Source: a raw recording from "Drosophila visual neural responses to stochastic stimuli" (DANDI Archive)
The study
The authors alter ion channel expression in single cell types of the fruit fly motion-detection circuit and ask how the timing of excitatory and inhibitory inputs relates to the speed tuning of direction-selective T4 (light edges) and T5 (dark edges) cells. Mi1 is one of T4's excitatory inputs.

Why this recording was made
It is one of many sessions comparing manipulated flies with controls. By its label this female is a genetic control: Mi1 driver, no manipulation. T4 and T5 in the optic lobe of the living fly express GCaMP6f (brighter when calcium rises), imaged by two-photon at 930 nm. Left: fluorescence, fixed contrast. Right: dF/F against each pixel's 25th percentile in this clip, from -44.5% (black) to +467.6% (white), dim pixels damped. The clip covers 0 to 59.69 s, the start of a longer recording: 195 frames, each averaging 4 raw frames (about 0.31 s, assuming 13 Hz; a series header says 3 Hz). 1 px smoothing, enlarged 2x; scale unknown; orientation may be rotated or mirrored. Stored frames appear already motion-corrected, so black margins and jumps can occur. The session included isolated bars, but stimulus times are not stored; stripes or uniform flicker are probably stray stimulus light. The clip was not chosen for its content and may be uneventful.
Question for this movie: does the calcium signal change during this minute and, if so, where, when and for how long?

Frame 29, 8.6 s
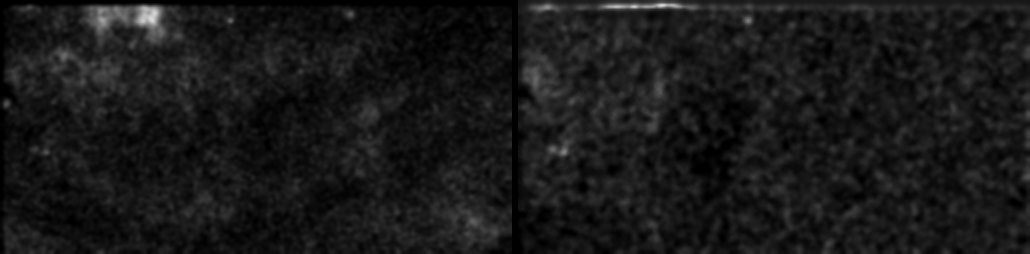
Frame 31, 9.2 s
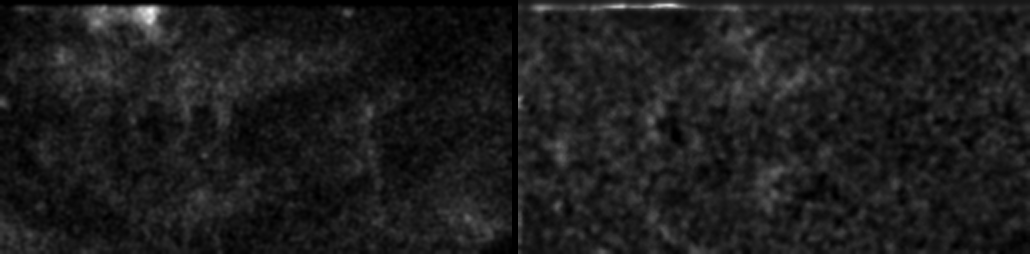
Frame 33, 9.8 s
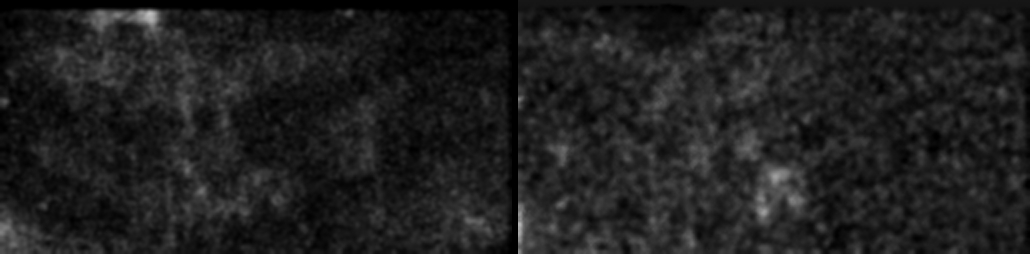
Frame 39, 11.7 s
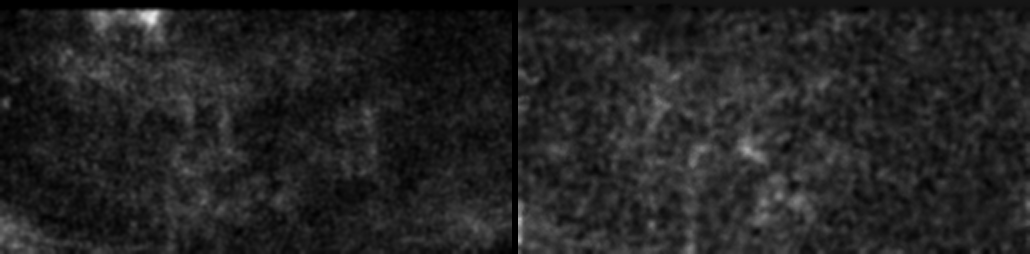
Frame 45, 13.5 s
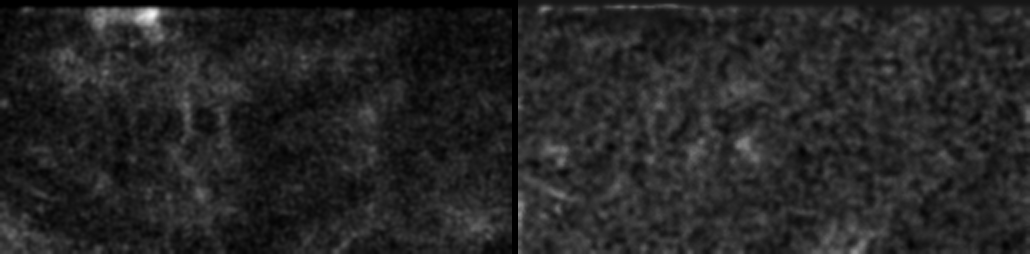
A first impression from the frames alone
The lateral side brightens first in every cycle, even when the sweep that follows runs outward. Seen: the broad rises at about 8.0, 32.6 and 57.5 s all begin with the lateral arc region and the lateral spot. In the second cycle the sweep then runs from mid-neuropil outward (33.8-35.4 s), so the lateral side is active at 33.2 s, before the sweep starts, and again when it arrives. A single edge crossing a simple retinotopic map should make the lateral side last in that cycle. Inference: there may be two response components, one early and independent of sweep direction (light onset, or an edge moving along another axis) and one ordered by motion. Alternatively the plane cuts two neuropils or layers with different maps.

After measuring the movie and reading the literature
A fixed early glow precedes the motion sweep
In this fly's visual brain one side of the image brightened first at all three broad rises, including the single one followed by a wave travelling the opposite way; the cause is untested, and two of five other recordings clearly show the same kind of repeat under one fixed rule.

What is missing comes first. No stimulus log is stored and raw 13 Hz repeats were not available, so the cause of the early rise is untested. The fixed-rule test in the other movies was positive in only 2 of 5, and the early activity is not confined to light epochs.

What is seen: in this control fly the T4/T5 signal rises broadly three times, about 24.6 s apart, and in 3 of 3 the lateral arc reaches half-height before the mid-neuropil: 8.26 against 9.33 s, 32.88 against 33.37 s, 57.60 against 58.26 s. The second lead is short, about 1.6 frames, but at 32.62 s the arc is 5.8 SD above baseline and mid-neuropil 1.1 SD. Onset runs lateral to medial across columns all three times (Spearman 0.85, 0.78, 0.86). Unregistered traces agree, control structures and placebo times show no step, and a focus proxy is stable. "Lateral" is the first reader's name for image left; true orientation is unknown.

A later transient sweeps inward after the first rise, 10.8-13.85 s, and outward after the second, 33.85-35.4 s. So the lateral side is active twice in the second cycle, as the first reader said. That key case happens once in this clip; the third rise is cut off before any sweep.

The sweeps are probably shared stimulus. They run one way near 12 and 24 s and the other way near 34 and 47 s in at least 3 of 5 other movies. Moving light and dark edges commonly open T4/T5 recordings, so the reversing sweep is ordinary retinotopy.

The early rise is less ordinary. In 437 an arc rises at 7.59, 31.91 and 56.61 s, before edge peaks at 11.7 and 34.5 s. Under one rule for every movie, maps before opposite sweeps match in 437 (r 0.59) and 965 (0.40, with frame shifts), but not in 849, 993 or 328. 849 matched only in a window chosen afterwards.

A single edge on a one-axis map should reverse the early order, and it did not. A direction-independent response to rising light is the leading account, at about 40%. Against it: the arc also rises at 43.4 s, alongside a medial stalk at 43.1 s, before a dark sweep, and nothing rises here near 28 or 52 s. Several edges, wrapping across screens, or cells tuned to another axis remain open. Control T4/T5 terminals are reported hardly to respond to flashes (PMC13211874). The source paper was not readable. This is a modest, probably stimulus-bound finding.

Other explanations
Multiple edges, edges wrapping over several screens, or a tilted edge axis: about 25%; cannot be tested without the stimulus log.
A different retinotopic map alone (chiasm inversion or second neuropil) with one edge: about 10%; against it, the early order stays the same while the sweep reverses.
Cells tuned to another motion axis in another layer: about 15%; the third rise could suit this, but the early rise also precedes both horizontal sweeps.
Stray stimulus light as the whole early rise: below 5%; it is local and survives background subtraction. Stray light or out-of-focus fluorescence does add about 6 grey levels to the slow pedestal.
Movement or focus: about 5%; the control structures and focus proxy do not step at the starts, but raw axial motion cannot be measured. The bright cluster lies at the frame edge and drifts: 120.5 (SD 7.6) to 134.5 at the first start against the 4.5-7 s baseline.
Noise: below 2% for rises 1 and 2.

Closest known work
PMC13211874 (opened, passages read): nearest. T4/T5 recordings start with ON and OFF edges in four directions; control T4/T5 terminals hardly respond to full-field flashes, and blocking C2 or C3 gives strong T4 responses to light onset. Same: edge protocol, a non-motion ON response in T4. Differs: there it appears on blocking; here an early, fixed-place rise precedes sweeps in an unmanipulated control. Left as possibly new: only that fixed-place timing, cause unknown.

PMC10522332 (opened, passages read): same laboratory; T4 and T5 sorted by light versus dark edges, three screens over 270 degrees, filters said to prevent light leakage. Nothing read there on early components.

PMC5047565 (opened, passages read): maps of T4/T5 terminals including regions shared by several motion directions. Gratings, no onset order.

PMC8371135 (opened, one passage read): Tm9 flash responses, not T4/T5 onset maps.

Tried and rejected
Tests the claim needs, and their result. Stimulus log: cannot be run, so the cause is untested. Onset maps at raw 13 Hz over all repeats: cannot be run, only this averaged first minute is available. Registration check: passed. Static-structure, placebo-time and focus controls: passed. Fixed-rule replication: 2 of 5, so against a general effect. Light-specificity: came out against; the arc rises at 43.4 s before a dark sweep. My first version said there was no comparable lateral rise in the dark half-cycle; that is withdrawn. My first version counted 849 as a clear repeat; under a fixed rule it is not.

Could processing have made it? Averaging four raw frames limits timing to 0.31 s and leaves the second lead at 1.6 frames, but should not put the arc ahead by 5.8 SD to 1.1 SD. I used the fluorescence panel, so the dF/F baseline plays no part; smoothing is spatial. Excerpting cuts the third rise before its sweep. It is one optical plane, so a depth projection is not involved. Out-of-focus light can blur regions and so weakens "mid-neuropil onset" as a local measure.

